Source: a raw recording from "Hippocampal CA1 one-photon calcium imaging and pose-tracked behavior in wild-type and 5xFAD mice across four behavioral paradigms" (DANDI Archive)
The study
One recording of many, collected to ask how CA1 cells represent place, movement, objects and context across days, genotypes (wild type, 5xFAD) and treatments (saline, MK-801). In this fear task, mice explore a chamber for 5 min, are shocked there seven days later, and are tested after another seven days.

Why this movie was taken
It is the first chamber exposure of F48, a wild-type female, 12 months old, freely moving, before any shock or injection in this task. Dorsal CA1 is seen through a GRIN lens; virally expressed GCaMP6s brightens as calcium rises in active neurons. Left: fluorescence, fixed contrast. Right: local dF/F above each pixel's 30th percentile in the clip, diffuse background removed, black 0 to white +33.8%; field-wide changes show only on the left. Clip 0-59.43 s, starting 8 s into the session; 178 frames, about 0.34 s apart, each averaging 10 raw frames, so faster events are blurred. Pixels 2.5 µm; rigid motion correction, no bleaching correction stated. The animal is not shown. Scored freezing: 0.0-0.3 and 26.2-27.4 s; the motion index (2 s means) is highest at 22-24 and 36-38 s.

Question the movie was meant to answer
Which cells in the field change in calcium during first exploration of the chamber, when, and is there any relation to the animal's movement or freezing?

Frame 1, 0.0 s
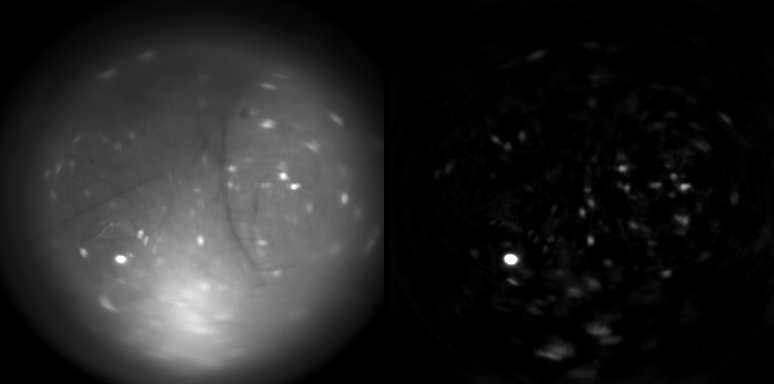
The tissue is dorsal CA1, where pyramidal cells, probably most of the labelled spots, lie in a thin sheet beneath the lens among interneurons, glia and blood vessels, which stand out as dark branching lines because haemoglobin absorbs light. When a neuron fires, especially in a burst, calcium enters through voltage-gated channels and binds GCaMP6s. The signal rises within a few hundred milliseconds and fades over a second or more, so it is a slow trace of recent spiking. In other recordings, CA1 cells fire sparsely, many at particular places, and new environments recruit their own subsets. This first exposure asks which cells join in before the chamber means danger.

Activity is already sparse and uneven. One neuron dominates, saturating the dF/F scale beside a row of fainter cells, consistent with a strong burst just before or during this frame, or with calcium that was already high. Dozens of others sit only modestly above their own baselines. The two bright cells beyond the long vessel show smaller dF/F, so much of their brightness is resting signal, from calcium or indicator level. The broad glow at one margin is probably out-of-focus tissue; one frame cannot show whether shared firing adds to it. Scored freezing covers only this instant, too brief to link to any cell.

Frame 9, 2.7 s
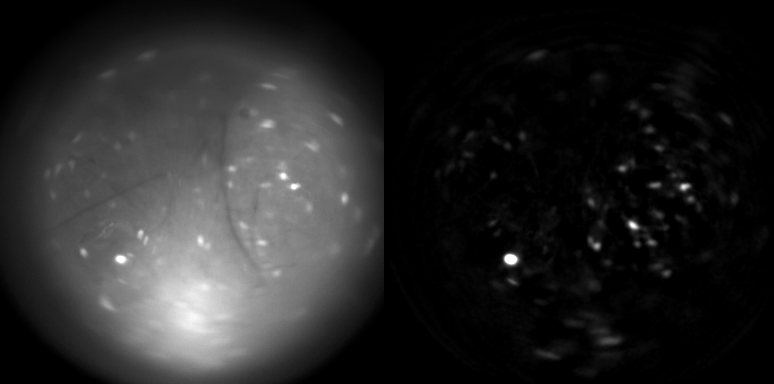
A small group of CA1 cells joins in abruptly between 1.7 and 2.4 s, while most of the field's cells stay near their earlier level. One neuron just beyond the long vessel goes from barely visible to among the strongest dF/F signals, and another lights up against the steadily bright central cell. Several dimmer cells near the first rise with them. Such a steep onset fits brief spike bursts driving calcium entry, with both signals still up at 2.7 s because GCaMP6s clears slowly. Shared place or movement input could explain the timing, but one coincidence cannot show it; freezing had ended about two seconds before.

The dominant neuron stays saturated, and its unclipped rim does not dim either, so its calcium is held up over these seconds, most simply by continued firing. Diffuse fluorescence dips slightly and then brightens by about 10% across the whole field, the marginal glow included, as these cells switch on. Out-of-focus neuropil firing could do this, as could a change in blood volume or focus.

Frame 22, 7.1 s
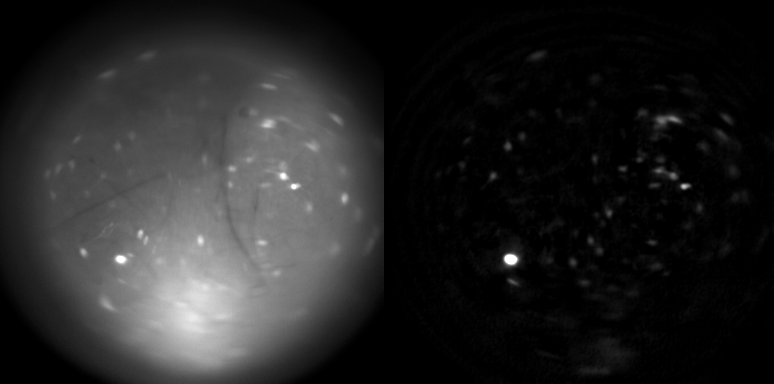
Activity passes among small groups of CA1 cells rather than building across the sheet. By 3.4 s a neuron beside the long vessel, opposite the cell that lit up earlier, switches on strongly, and thin signals run from it toward a dimmer spot, probably calcium in its dendrites or in overlapping processes. Both neurons stay bright to 4.7 s, which suggests continued spiking, since a single brief burst would usually have been fading. By 5.7 s both have dropped sharply, while a tight cluster near them and several cells farther beyond the vessel have risen. That second group has mostly faded by 7.1 s, leaving a few of the farther cells active.

Successive recruitment could reflect changing place or movement input. The busiest moment beyond the vessel, 5.4-5.7 s, falls in a 2 s bin with a motion index about three times that before or after it (564 against about 184), which makes movement a reasonable candidate; position is unknown. A small focus shift might contribute to the abrupt swap, although the dominant neuron remains in place and saturated. No freezing is scored here.

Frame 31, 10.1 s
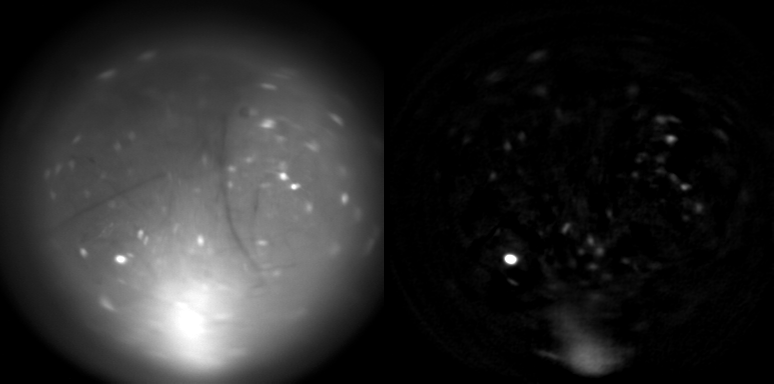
The system now shows two separate changes: a brief handover among individual CA1 neurons, and a slower, broad calcium-like rise at the margin. Beyond the long vessel, one cell group peaks at 7.4 s. By 8.1 s a neighbouring neuron and another closer to the vessel have switched on. Both fade from about 9 s, and the one nearer the vessel is weak by 10.1 s, as expected when bursts stop and calcium is cleared. A few dim cells nearer the centre come up late.

The marginal signal instead builds from about 8 s and jumps between 9.4 and 10.1 s, locally by about 40%, while those neurons decline and the rest of the field hardly changes. It covers roughly 300 µm and stays in place. That separates it from both the in-focus cells and any field-wide brightening. It probably reflects neuropil or cell bodies outside the focal plane; local blood volume is a weaker candidate for so large a rise. Virally expressed GCaMP can itself cause confined hippocampal calcium waves 200-300 µm wide, but those creep across the tissue [PMC11265795], and no clear travelling front shows here.

The dominant neuron's core is still saturated, but its unclipped rim begins to dim from about 8.5 s, so its calcium has started to fall. No freezing is scored here.

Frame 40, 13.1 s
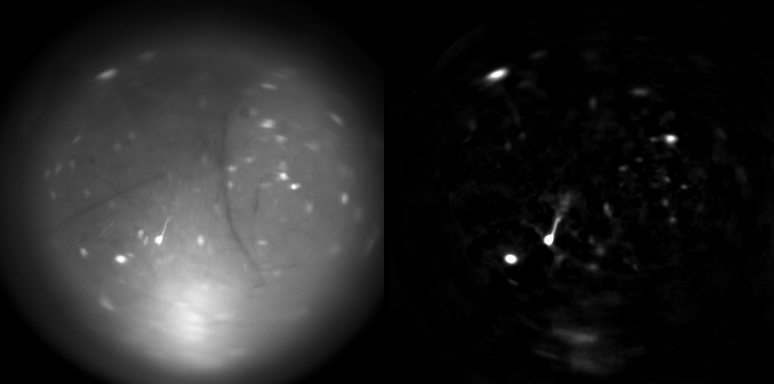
Three CA1 neurons now switch on with very different kinetics, pointing to separate firing patterns rather than one shared event. A cell near the far margin climbs steadily from 10.7 s to near saturation at 12.8 s, as expected if repeated spikes add calcium faster than it is cleared. A neuron beyond the long vessel, dimly active before, jumps between 11.4 and 12.1 s.

Between 12.1 and 12.8 s, a neuron near the dominant cell lights up from almost nothing, together with a thick process about 90 µm long that ends in a diffuse spray, and finer branches around the soma. This is probably a strong burst that carried calcium into a dendrite. Which dendrite is unclear: imaging from above CA1 usually reaches basal dendrites and only transverse offshoots of apical ones [PMC9249394], so it could be a basal dendrite, an interneuron's, or an apical trunk in tilted tissue. In other CA1 work, dendritic plateau potentials can create place fields, but this movie cannot show that here.

The marginal glow peaks near 10.4 s and then fades, further separating it from these cells. No freezing is scored.

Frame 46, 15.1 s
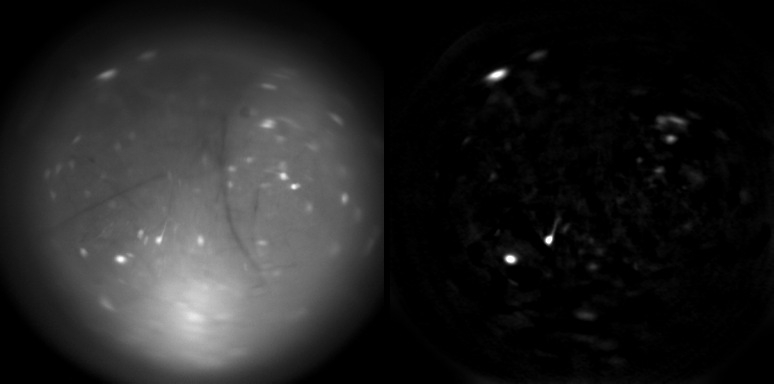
The neuron with the labelled process is clearing its calcium, most visibly from its dendrites. The diffuse spray and fine branches fade between 13.1 and 14.4 s and the trunk dims and thins, losing half its signal within about a second, while the soma is still bright at 15.1 s. This fits one strong burst followed by little further firing. Thin dendrites usually clear calcium faster because of their high surface-to-volume ratio, although the spray also started weaker and would drop from view first.

A small cell beside that trunk is on by 13.4 s, strongest near 14 s and largely faded by 15.1 s, a brief response. Beyond the long vessel, the neuron that jumped earlier declines as a patch next to it builds from 14.1 s, probably several neighbouring cells or partly out-of-focus ones. The far-margin neuron stays near saturation, suggesting continued spiking, and a cell near it brightens late.

The marginal glow keeps fading. No freezing is scored, so this turnover again occurs without it.

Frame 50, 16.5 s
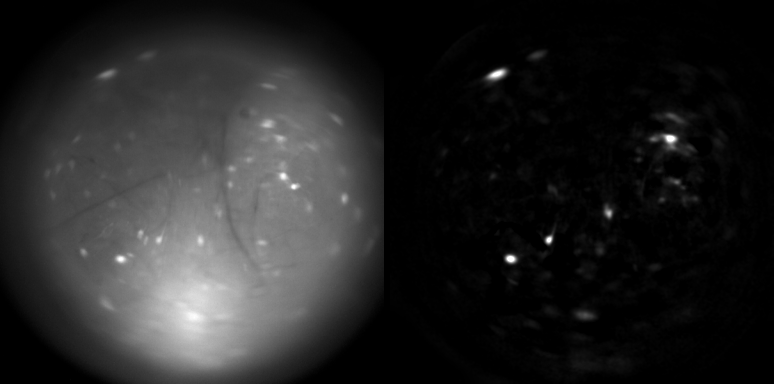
A new recruitment begins at the end of this interval, while the neuron with the labelled process continues to clear its calcium. Beyond the long vessel, a neuron still weakly active at 15.1 s starts rising at 16.1 s and reaches near saturation by 16.5 s, probably a fresh burst, perhaps added to calcium left from its earlier activity. Just across the vessel, a cell barely distinguishable before appears at 16.1 s and is brighter by 16.5 s. The patch beside the first neuron stays on without a matching jump, so this is not a uniform rise in that group.

The process is now faint and its soma smaller and dimmer, at about half its peak, the slower somatic decay expected after its dendrites cleared.

The marginal glow stops fading and brightens as these cells switch on, together with a rise of several percent across the whole field. Shared input, including out-of-focus neuropil, could produce this, although blood volume could contribute. The dominant and far-margin neurons remain bright, the dominant one still slowly dimming at its rim. No freezing is scored.

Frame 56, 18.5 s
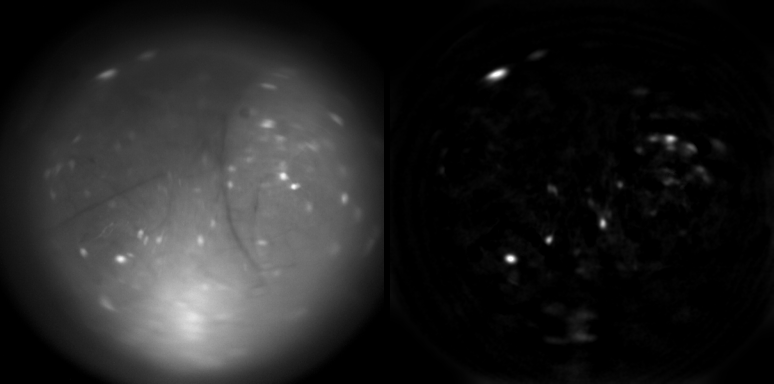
Active CA1 cells hand over within a small neighbourhood beside the long vessel. The neuron that came on at 16.1 s fades from 16.8 s, is below half by 17.5 s and nearly gone by 18.1 s, so its response was brief. At 18.1 s a different neuron a short distance away switches on sharply and is still bright at 18.5 s, probably a fresh burst driven by separate input. These are the same two neighbours that fired at 5.7 s and 3.4 s, now in the opposite order, so their sequence is not fixed.

Beyond the vessel, the strongly recruited neuron holds until about 17.5 s, then declines as several neighbours stay active or brighten, so activity there becomes spread over more cells.

Signal near the far end of the labelled process rises around 17 s while its soma keeps dimming. This suggests another cell or process, rather than a second burst in the same neuron.

The marginal glow peaks around 17.5 s and eases before the new cell appears, arguing against a fixed link between them. No freezing is scored.

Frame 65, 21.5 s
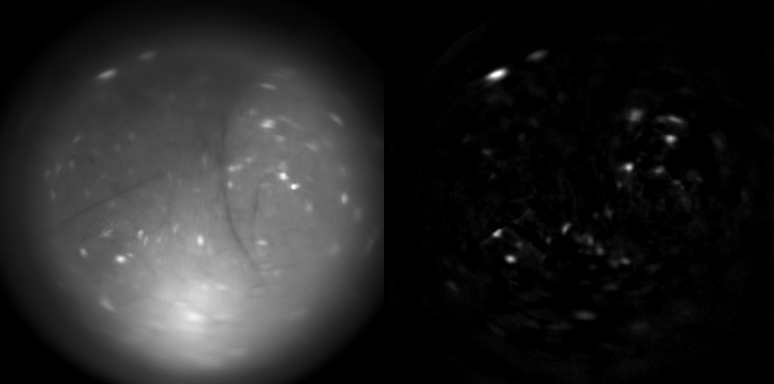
CA1 activity turns over twice here, while the dominant neuron goes on slowly clearing its calcium. Its core drops out of saturation between 18.8 and 19.5 s, but its unclipped rim has been fading smoothly since about 8.5 s and is now near half its early level, so this is a long decline and not a sudden stop. Such slowness suggests firing that wanes gradually, or unusually slow calcium handling; steadily bright cells dim by about 15% over the same period, so focus accounts for only part. The neuron recruited beside the long vessel at 18.1 s fades by 19.5 s, as a curved cell closer to the dominant neuron switches on and stays active. Beyond the vessel, an elongated cell rises from 19.5 s, peaks at 20.5 s and declines from 21.2 s, while its neighbour dims.

A second group appears between 20.8 and 21.5 s: a neuron just beyond the vessel, a patch farther along it, and a cell near the dominant one with thin lines that may be dendrites. That dimmed neighbour also recovers, suggesting renewed spiking. Shared input is possible, but a small focus shift could add to the fine lines. Diffuse fluorescence falls until 20.8 s and rebounds with this second group. No freezing is scored, and the 22-24 s motion peak has not yet begun.

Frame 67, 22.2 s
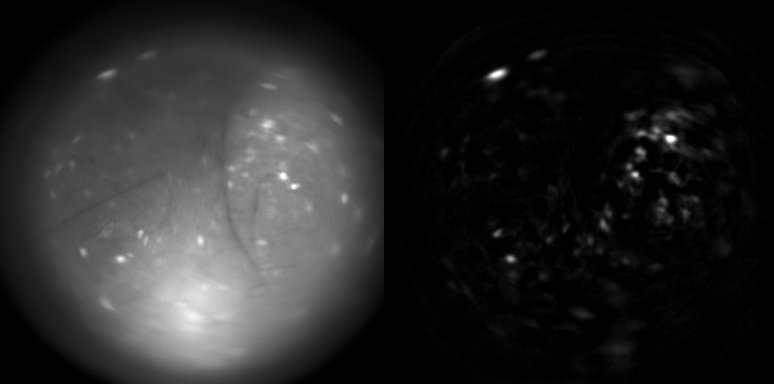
A local population of CA1 cells beyond the long vessel now activates almost together, on top of a brightening of the whole field. Between 21.5 and 22.2 s, one already active neuron climbs to near saturation. Several neighbours appear, including one close to the neuron that switched on just beyond the vessel, which itself dims. A mottled patch deeper in the group also rises, probably neuropil and out-of-focus cells. Common excitatory input or reduced inhibition could produce this.

Sharp activity on the other side of the vessel does not follow: the cell near the dominant neuron fades with its thin lines, and the far-margin neuron stays strong, so the recruitment of distinct cells is local. Diffuse fluorescence, however, is up by about 15% over 20.8 s on both sides of the vessel. That shared component may be neuropil driven by a change in network state, blood volume or slight focus change.

Both rises begin by 21.5-21.8 s, close to the 22-24 s motion peak. A link to movement is plausible, but 2 s means cannot show which came first. No freezing is scored.

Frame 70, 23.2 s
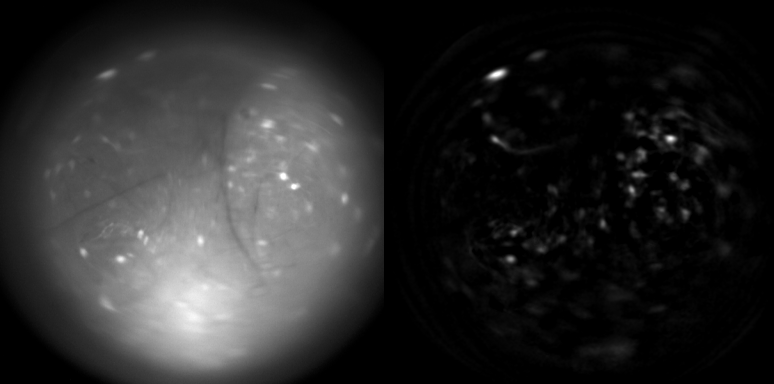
Recruitment now spreads across the long vessel, while the group beyond it changes members rather than building further. There, a neuron beside the vessel switches on by 22.5 s, and smaller cells farther in become distinct by 23.2 s. The nearly saturated neuron eases slightly, and some early responders fade, so calcium is clearing in part of the group as other cells begin to fire.

On the opposite side, a long, thin, curved process brightens between 22.5 and 22.8 s from a brighter spot at one end, and is still up at 23.2 s. It is probably a dendrite filling with calcium after a burst in its parent cell. Thin lines near the dominant neuron return at the same time, followed by a cluster of dim cells.

This falls within the 22-24 s motion peak, so movement-related input is plausible. However, a small focus or tissue shift could also bring fine processes into view together, and may explain part of this spread. The far-margin neuron stays saturated. No freezing is scored.

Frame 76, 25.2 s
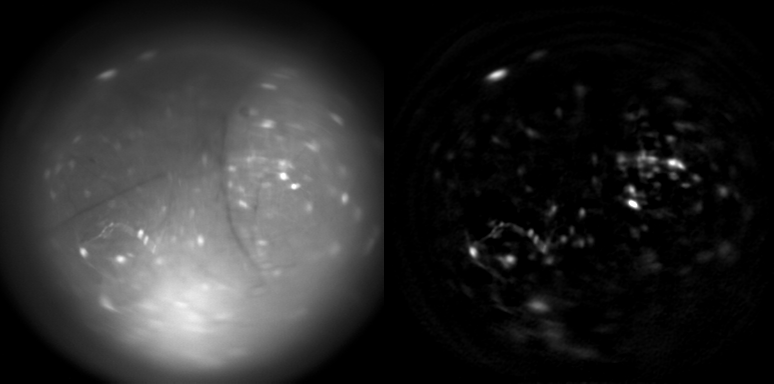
CA1 recruitment comes in two waves here, the first within the 22-24 s motion peak and the second just after it, while the motion index is still high (631, against about 130-180 in quiet bins). At 23.5 s a neuron between the dominant cell and the long vessel, one beyond the vessel and one near the opposite edge switch on together. They dim by 24.5 s, and the long curved process fades too, as expected when firing stops and calcium is cleared. Field-wide fluorescence peaks at 23.5-23.8 s and eases only slowly.

Between 24.5 and 24.8 s, a neuron beyond the vessel jumps to near saturation beside a neighbour that brightens with it more weakly, while a band of cells and thin streaks brightens farther in. This probably reflects spike bursts from shared input, with the streaks perhaps being dendrites.

Near the dominant neuron, a cell brightens gradually from 23.8 s as its surrounding thin branches sharpen. It roughly doubles while steadily bright cells gain about 20%, so focus alone does not explain it; sustained calcium in soma and dendrites fits better. The far-margin neuron stays strong. No freezing is scored; the next bout starts at 26.2 s.

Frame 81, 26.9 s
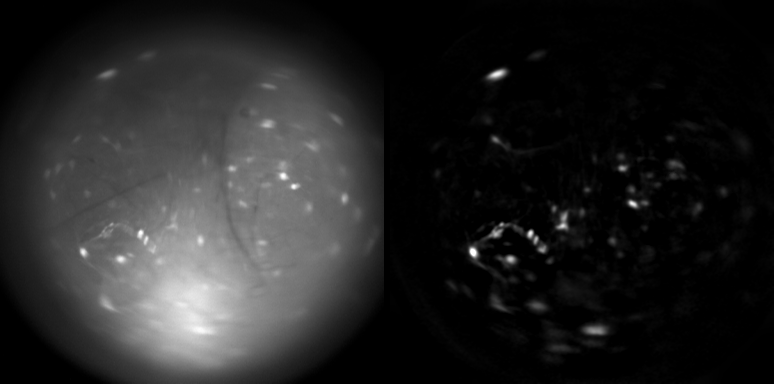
CA1 activity shifts away from the group beyond the long vessel as its calcium clears. The band of cells and streaks fades steadily from 25.5 s, and the nearly saturated neuron declines more slowly, as expected when most of the group stops firing after its shared burst.

As freezing begins at 26.2 s, diffuse fluorescence drops by about 10% across the whole field by 26.9 s, the steepest fall so far, and most cells beyond the vessel go quiet. Reduced neuropil activity as the animal stops moving could explain this; a change in blood volume or focus could too.

Across the vessel, new responses start at the same time: a cell with a forked outline, probably soma plus proximal dendrite, brightens through 26.9 s, as does a neuron within the marginal glow. The long curved process returns at 26.5 s, suggesting renewed dendritic calcium. The branched neuron near the dominant cell stays bright and a neighbouring row of cells rises in step with it, fitting continued firing there.

The group's fading began before freezing, so freezing did not start it, although much of the loss falls within the bout. One bout cannot establish a link, and the curved process also lit during high motion. The far-margin neuron remains strong.

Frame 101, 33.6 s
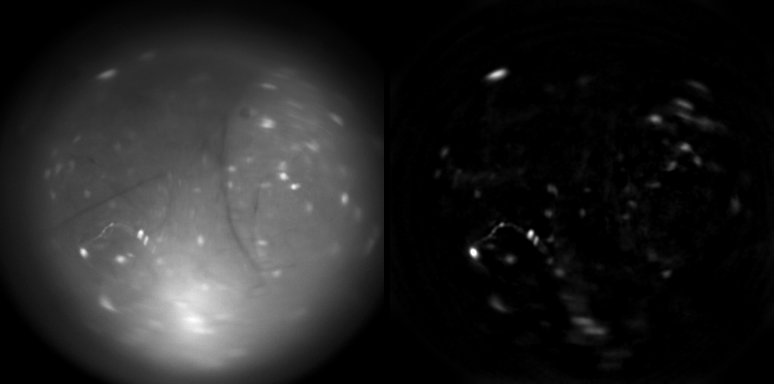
The CA1 group beyond the long vessel fires again, then clears and gives way to cells nearer the edge. By 29.2 s a dense band of its neurons and surrounding neuropil has risen together, probably from shared excitatory input. The previously near-saturated neuron peaks again at 29.5-30.2 s as the band begins to dim; its neighbour, up just before the band at 28.5 s, brightens again by 31.2 s. Both are weak by 33.6 s, when several edge cells stand out.

Diffuse fluorescence, low at the end of freezing, recovers by 28.2 s as movement resumes. This wave precedes the 36-38 s motion peak, so the group does not need peak movement to activate, though the animal is moving (index 455, against 134 around the bout). The forked cell and curved process are already dimming at 27.9 s and mostly gone by 29.2 s, brief responses whose overlap with freezing may be chance.

Near the dominant cell, the branched neuron keeps its soma and main process bright while finer branches fade, fitting reduced dendritic calcium with continued somatic firing. The diffuse glow falls by 33.6 s as small vessels look sharper, so focus or blood volume may contribute. The far-margin neuron stays strong.

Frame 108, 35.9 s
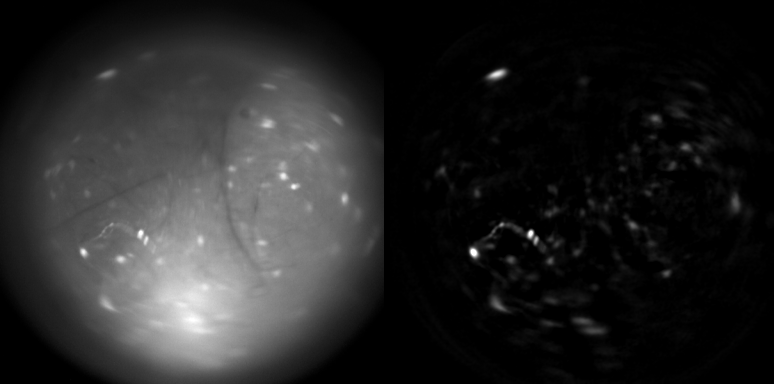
CA1 activity changes from a few distinct edge cells to weak, scattered signals on both sides of the long vessel. The edge group beyond it fades through 34.9 s, as expected when its firing falls and calcium clears. A neuron farther along that edge brightens from 34.9 s and holds, probably through separate input. By 35.9 s many small spots have appeared around the vessel, none close to the strength of earlier bursts. They may be sparse spikes in many cells or neuropil, but slight tissue motion could produce similar mottling.

Diffuse fluorescence reaches its lowest point at 33.9 s and then climbs by about 13% across the whole field by 35.9 s, the marginal glow less than the rest, while vessels stay visible and bright cells sharp. This favours widespread out-of-focus neuropil activity or a blood-volume change over a large focus shift. The branched neuron's soma and main process stay strong, with the process broader near the neighbouring row, and the far-margin neuron persists.

The spread begins just before the 36-38 s motion peak, so rising movement could contribute. No freezing is scored.

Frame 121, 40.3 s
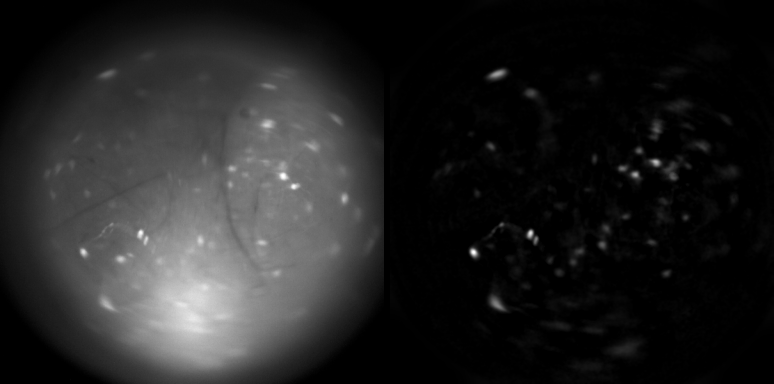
The CA1 group beyond the long vessel gives one of its broadest recruitments of the recording, inside the 36-38 s motion peak. Weak spots around the vessel strengthen until 36.6 s as diffuse fluorescence brightens across the field. Then two neurons beyond the vessel emerge by 37.3 s, and between 37.3 and 37.6 s several more switch on, so that about ten sites there are active at 37.6-37.9 s. The steep, near-simultaneous onset fits a shared excitatory drive, and its timing makes movement-related input plausible; slight motion or blood volume may inflate the weaker spots but not these strong bursts.

The first pair peaks near 37.9 s and clears slowly, as expected after bursts. Some neighbours fade and then fire again at 39.6-40.0 s, so by 40.3 s a trio beside the first pair is stronger than it, a local handover that continues after the motion peak. Across the vessel, a small cell with a diffuse halo appears at 38.9 s and fades as a neighbour brightens.

The branched neuron's process thins and dims while its soma eases only slightly, fitting declining dendritic calcium first. The far-margin neuron also begins to ease. No freezing is scored.

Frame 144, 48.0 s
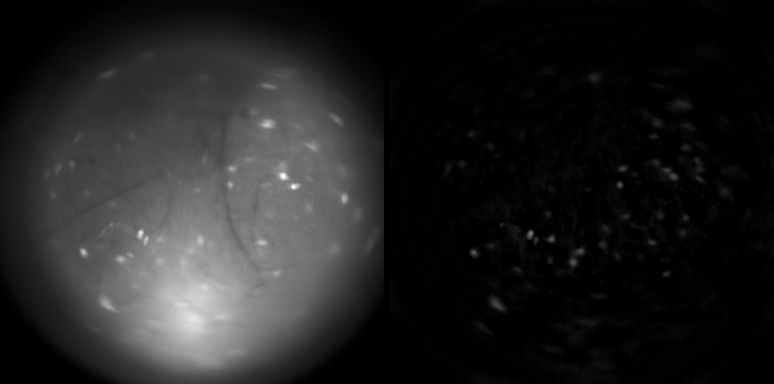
The longest-lasting CA1 responses now clear, leaving weaker firing spread over small local groups. The far-margin neuron fades throughout, weak by 44.3 s and gone by 47.3 s. The branched neuron's soma falls just as gradually, to under a third of its earlier dF/F by 48.0 s, as its process breaks into fragments. Cells with stable resting brightness do not dim alongside them, so reduced firing and calcium clearance explain this better than bleaching.

Along that process a compact spot brightens from 42.0 s, peaks at 43.0 s and is much weaker by 44.3 s, either an overlapping soma or a local dendritic calcium rise. Beyond the vessel, the trio gives way to cells nearer the edge by 41.6 s, one of its members fires again at 46.0 s, and another edge cell with a diffuse halo is bright at 45.3 s and fading by 46.7 s. Between the dominant cell and the vessel, the small cell that fired near 39 s is on again by 46.7 s, peaks at 47.0 s and has faded by about 40% at 48.0 s, when a few dimmer neighbours join, probably through fresh local input.

This turnover occurs outside scored freezing and the motion peaks, so neither is needed for it.

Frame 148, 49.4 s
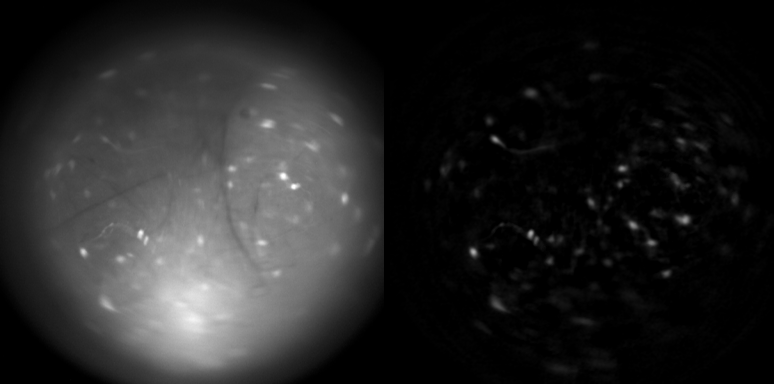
A CA1 neuron near the opposite edge from the marginal glow probably fires a strong burst that carries calcium into its dendrite. Between 48.3 and 48.7 s, a long curved process lights up along its visible length, brightest at one end and tapering away, and stays up through 49.4 s. It follows the same path as the process that lit at 22.8 s and at 26.5 s, so this is a repeat response of one structure. Two nearby cells switch on with it, suggesting shared input.

The cluster between the dominant cell and the vessel fades, so its rise was brief. Beyond the vessel, neurons beside it and deeper in brighten gradually from 48.7 s and are strongest at 49.4 s, another local handover.

Near the dominant cell, the branched neuron's process becomes a continuous arc again by 49.4 s as its soma about doubles in dF/F, so this neuron is reactivated after its long decline. A small focus shift could sharpen the arc, but steady bright cells argue against a large one.

The 48-50 s motion bin is the third highest of the clip (656), so movement may contribute, though the curved process also lit during freezing. No freezing is scored here.

